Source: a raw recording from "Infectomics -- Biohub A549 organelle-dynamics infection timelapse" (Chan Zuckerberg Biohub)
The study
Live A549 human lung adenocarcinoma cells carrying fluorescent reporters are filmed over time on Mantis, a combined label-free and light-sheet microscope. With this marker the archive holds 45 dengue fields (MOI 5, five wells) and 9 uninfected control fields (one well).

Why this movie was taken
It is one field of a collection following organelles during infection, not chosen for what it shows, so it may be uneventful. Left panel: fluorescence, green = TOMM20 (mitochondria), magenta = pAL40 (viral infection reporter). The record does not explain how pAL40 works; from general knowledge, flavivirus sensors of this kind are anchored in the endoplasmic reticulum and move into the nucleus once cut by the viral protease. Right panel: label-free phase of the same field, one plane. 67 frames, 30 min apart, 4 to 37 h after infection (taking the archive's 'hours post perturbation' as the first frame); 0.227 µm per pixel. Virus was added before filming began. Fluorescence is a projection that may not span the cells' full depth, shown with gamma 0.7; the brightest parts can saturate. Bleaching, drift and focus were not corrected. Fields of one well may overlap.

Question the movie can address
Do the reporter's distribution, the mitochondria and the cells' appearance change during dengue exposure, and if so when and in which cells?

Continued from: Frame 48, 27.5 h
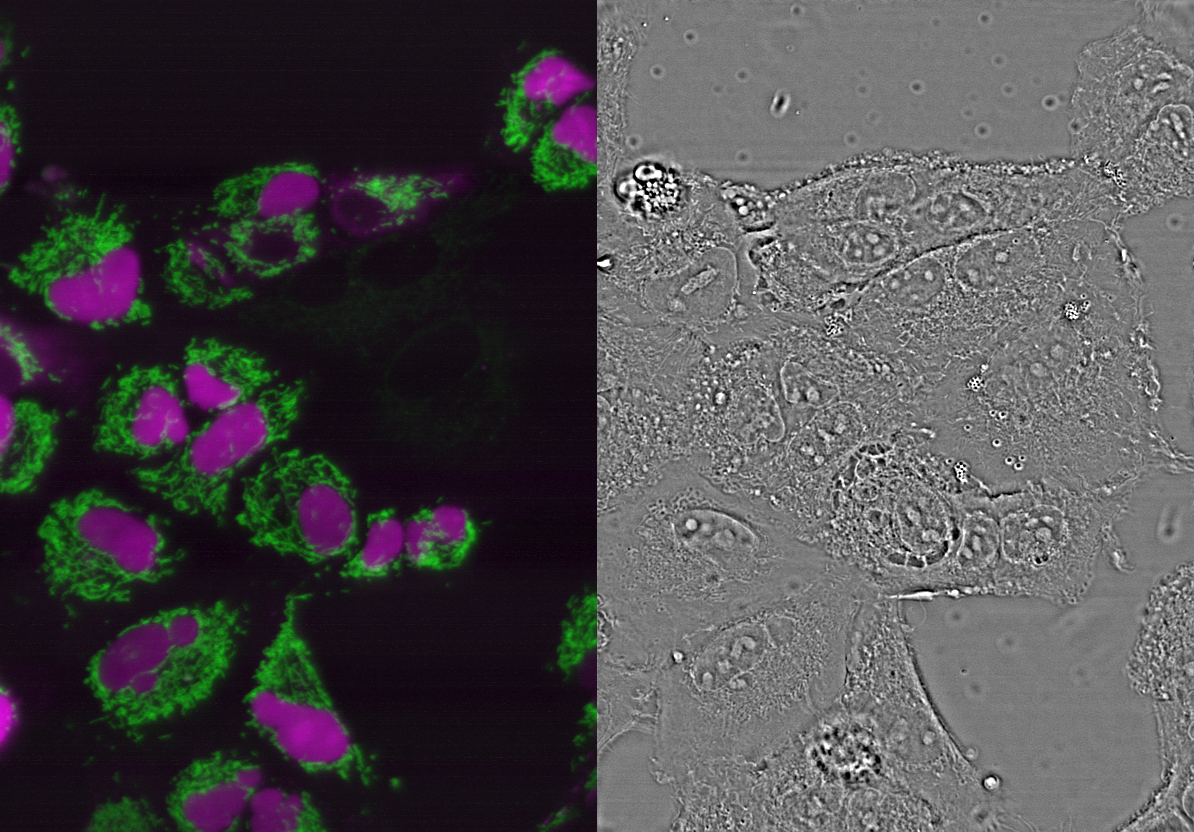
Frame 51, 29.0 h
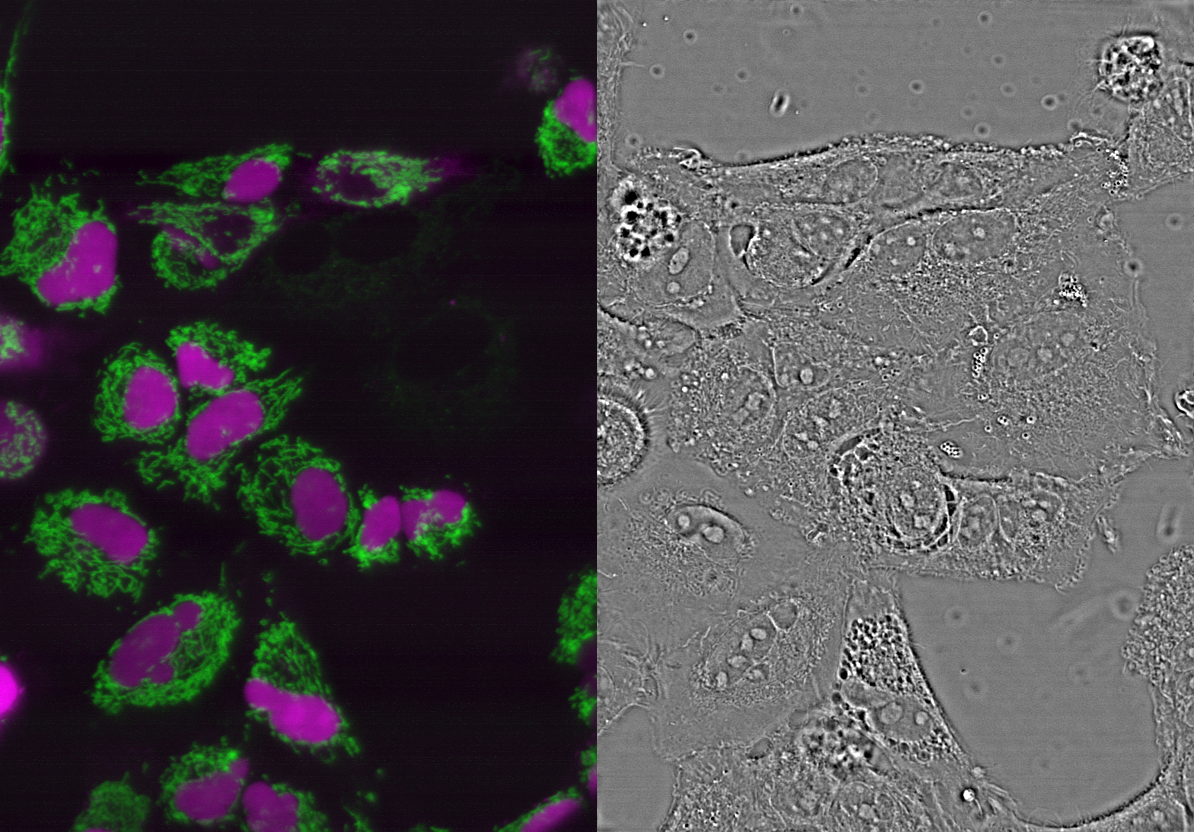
A third protease-positive cell dies, again abruptly. At the upper right edge, one of the two filled-nucleus neighbours contracts into a blebbed body with retraction fibres by 28 h. By 28.5 h it is a granular ball with scattered mitochondrial pieces and little pAL40, and both markers fade further by 29 h. Blebbing suggests apoptosis followed by leakage, though lifting out of the imaged depth could add to the loss.

Cytoplasmic vacuolation reaches a second cell, the tapered one below the gap: small vesicle-like bodies appear by 28 h and crowd its upper cytoplasm by 29 h. Its mitochondria and filled nucleus persist, as in the larger lower-edge cell, so vacuolation is not immediately lethal. Viral membrane stress is plausible.

At the left edge, a cell with a filled nucleus becomes a smooth sphere by 29 h, with dispersed reporter and mitochondrial fragments, favouring mitosis. The dimmed upper-edge cell keeps dense mitochondria without rounding, weakening the suspicion of injury. The uppermost cell's daughters still have unfilled nuclei.

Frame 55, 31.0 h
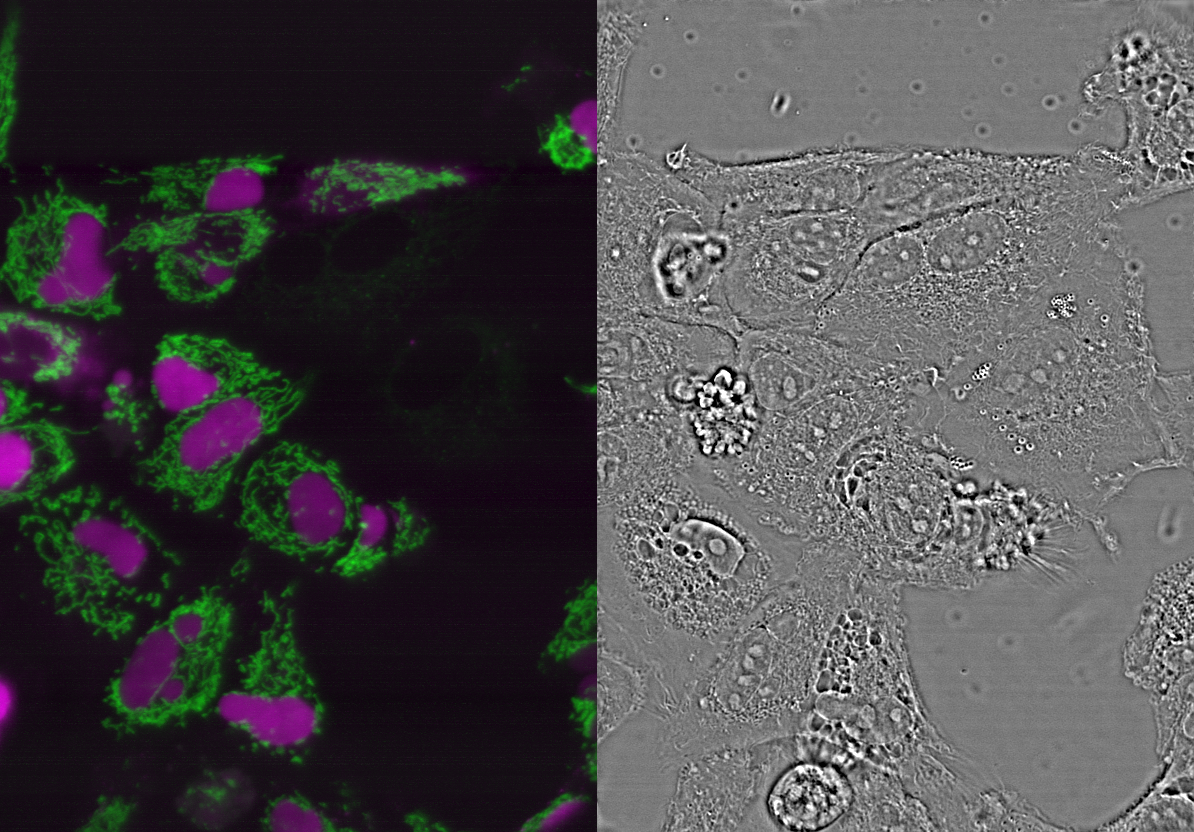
Death is accelerating among protease-positive cells, with three more collapsing in two hours. A bottom cell contracts into blebs at 29.5 h, then becomes a sphere that loses most of both markers by 31 h. The leftmost cell of the middle cluster has thread-like mitochondria and a filled nucleus at 30 h, but by 30.5 h it is blebbed around a shrunken pAL40 body and clumped mitochondria. The outer lower-edge daughter looks intact at 30.5 h; at 31 h it blebs on retraction fibres and loses its pAL40 nucleus. Blebbing and nuclear shrinkage suggest apoptosis; increasing numbers favour viral cytotoxicity, without excluding crowding or culture stress.

Vacuoles now crowd the large left-hand cell, whose mitochondria spread sparsely around them, and enlarge in the tapered cell. The larger lower-edge cell survives with less prominent vacuoles, so vacuolation need not commit a cell to death.

The left-edge sphere respreads with nuclear pAL40, supporting mitosis. The right daughter of the uppermost cell survives with its nucleus unfilled, and the left one probably does too, overlapped by the dimmed cell. A second labelled exception crawls in from the left border, with pAL40 filling its cytoplasm around a darker nucleus.

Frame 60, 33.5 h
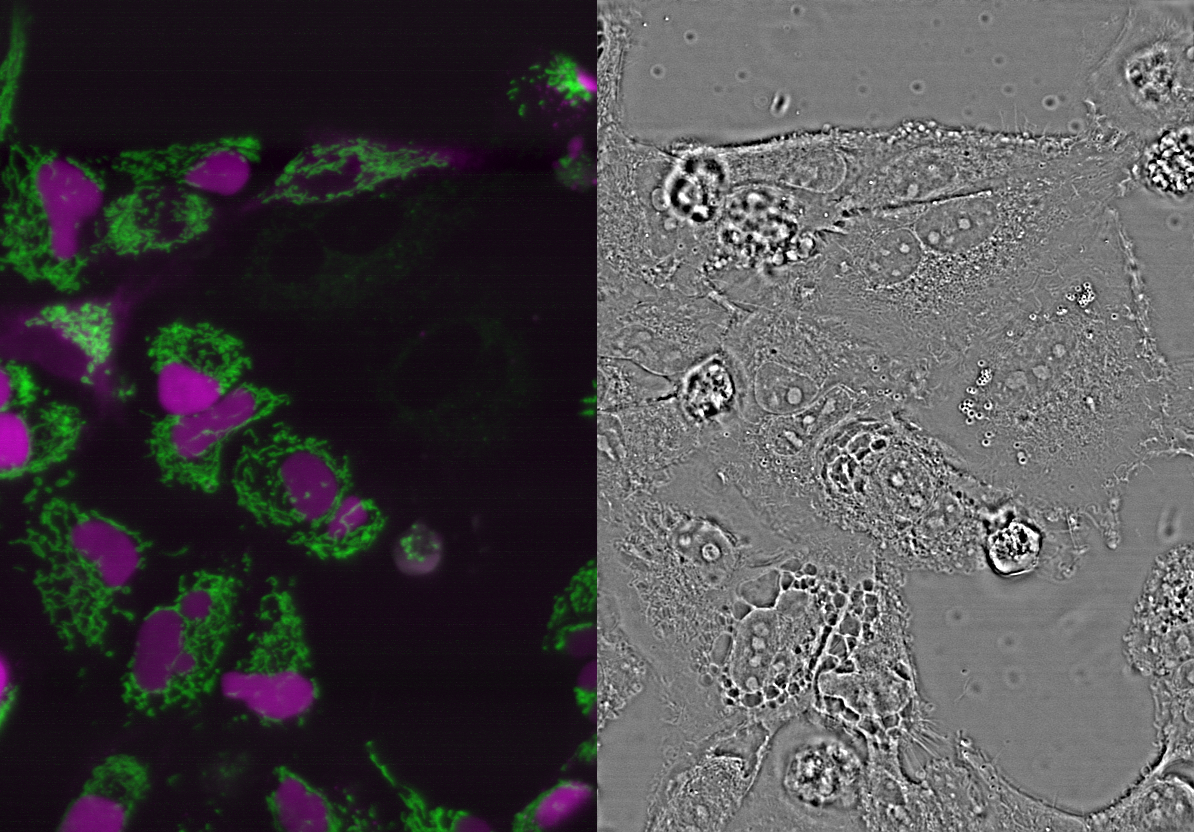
Vacuolation spreads but can reverse, so it looks like a survivable stress rather than a fixed step toward death. Vesicles line the surviving, upper droplet-filled cell from 31.5 h and swell into a chain around its nucleus by 33.5 h. Its tapered neighbour fills further, yet both keep filled nuclei and thread-like mitochondria. Meanwhile the large left-hand cell loses most of its vacuoles by 33.5 h, perhaps by fusing or emptying swollen endosomes, or by ER recovery.

Deaths continue. At the upper right, a pAL40-filled cell blebs at 32.5 h, its reporter splitting into small bodies, and becomes a faint granular ball by 33 h. The outer lower-edge daughter turns from blebs into a smooth, nearly empty sphere, probably by secondary necrosis, while its sister survives. In the upper group, the small cell whose nucleus had dimmed earlier contracts into a blebbed mass at 33.5 h and loses its pAL40 nucleus, most likely dying.

Its collapse uncovers the left daughter of the uppermost cell, intact with an unfilled nucleus. Both daughters thus still exclude reporter, 17 h after division. The cell from the left border does too, its nucleus about two-thirds as bright as its cytoplasm, so these well-labelled cells show little protease beside dying neighbours.

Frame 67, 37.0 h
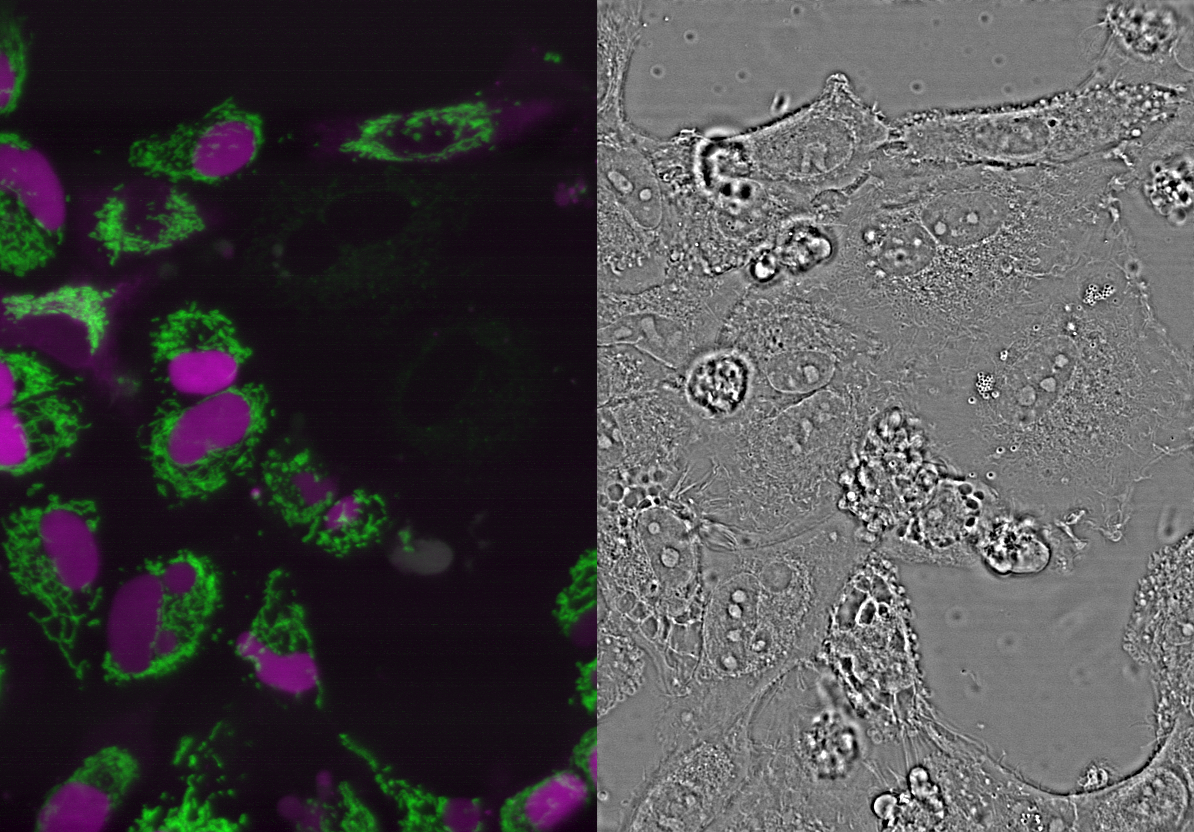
Vacuolation proves reversible but not harmless. The larger lower-edge cell, vacuolated since about 26 h, still has a spread mitochondrial network and filled nucleus at 36.5 h, then collapses by 37 h into blebs with mitochondrial pieces and a small, dim pAL40 remnant, probably apoptosis. Its narrow sister-side neighbour, also vacuolated from about 35 h, contracts beside it. The upper droplet-filled cell largely clears its vacuoles by 35 h and stays healthy-looking nearly 30 h after its nucleus turned positive, while the tapered cell remains full and its nucleus looks squeezed. Vacuoles return in the large left-hand cell from about 35 h, so this stress can fluctuate.

The contracted upper-group cell blebs and then swells into smooth lobes without respreading, confirming death rather than mitosis. A bottom cell also blebs at 37 h around small pAL40 bodies.

Both daughters of the uppermost cell still exclude reporter, over 20 h after division. Protease signal thus preceded deaths by many hours, and survivors keep their mitochondrial networks until sudden collapse. Uninfected fields of the same collection show only occasional deaths and no nuclear filling, so viral cytotoxicity is likely, though they come from a single well and other stresses could contribute.

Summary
Dengue genomes are translated at the ER. The NS2B-NS3 protease probably cuts pAL40 there, releasing reporter into the nucleus, as in a published reporter of this design (PMC9640912). At 4 h these A549 cells keep pAL40 mostly in the cytoplasm, with mitochondria as threads or short rods around intact nuclei. The two droplet-filled cells accumulate nuclear pAL40 from about 7.5 h, and by 11 h many neighbours have filled nuclei; the upper cell of the middle pair turns only from about 15.5 h.

These cells keep crawling and dividing. At mitosis mitochondria scatter as fragments and nuclear pAL40 disperses; both are reversed soon after division. The lower-edge daughters refill their nuclei within half an hour (18.5 to 19 h), favouring re-import of reporter already cut. The uppermost cell divides at 16 to 16.5 h, yet both daughters' nuclei remain unfilled at 37 h.

The first death, at 21 h, is the lowest droplet-filled cell, about 13 h after its nuclear signal began to rise. Blebbing deaths become more frequent from 29.5 h, reaching about ten by 37 h. Vacuoles appear from 26 h, clear in some cells and persist in others. Most survivors retain mitochondrial networks.

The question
The movie answers this largely, with help from uninfected fields. Reporter redistribution is clear: most nuclei are dark at 4 h, many are filled at 11 h and most well-labelled cells at 18.5 h, excluding the uppermost lineage and, later, a cell that crawls in from the left border. In the uninfected fields examined, all from one well, pAL40 stays out of nuclei through 37 h, so the change goes with dengue exposure. Cell appearance changes later, with death from 21 h and vacuolation from 26 h. Uninfected fields show occasional deaths among many more cells and no comparable vacuolation, while another dengue field shows nuclear filling, vacuoles and deaths. Mitochondria show no consistent early change. Fragmentation accompanies mitosis or collapse, while displacement accompanies crowding or vacuoles; gradual TOMM20 dimming also occurs without virus. Viral cytotoxicity is likely, but there is no independent viral marker, and daughters can inherit cleaved reporter, so nuclear signal need not mean protease is active at that moment.

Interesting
Both daughters of the uppermost cell keep reporter out of the nucleus for over 20 h after division, among positive neighbours. The lineage may have escaped infection or restrained it; I am confident of the pattern, not the cause. Staining for NS3 and double-stranded RNA after filming, plus an interferon reporter, would separate these.

The two droplet-filled neighbours turn positive together at about 7.5 h, yet the lowest dies at 21 h while the upper one vacuolates, clears by about 35 h and survives to 37 h. Time of protease onset therefore does not set time of death. The large left-hand cell also loses and regains vacuoles. Swelling endosomes or ER could explain this; I am confident of the fluctuation, unsure of the compartment. Dextran uptake, LAMP1 and an ER marker would identify it.

Island cells that barely express either marker stay flat and intact in phase through 37 h, while deaths cluster among well-labelled cells. They may be uninfected, or reporter expression may sensitise infected cells; expression and light alone killed few uninfected cells. Confidence is low with so few cells. Comparing death against expression in infected and uninfected fields, with viral RNA staining, would test this.

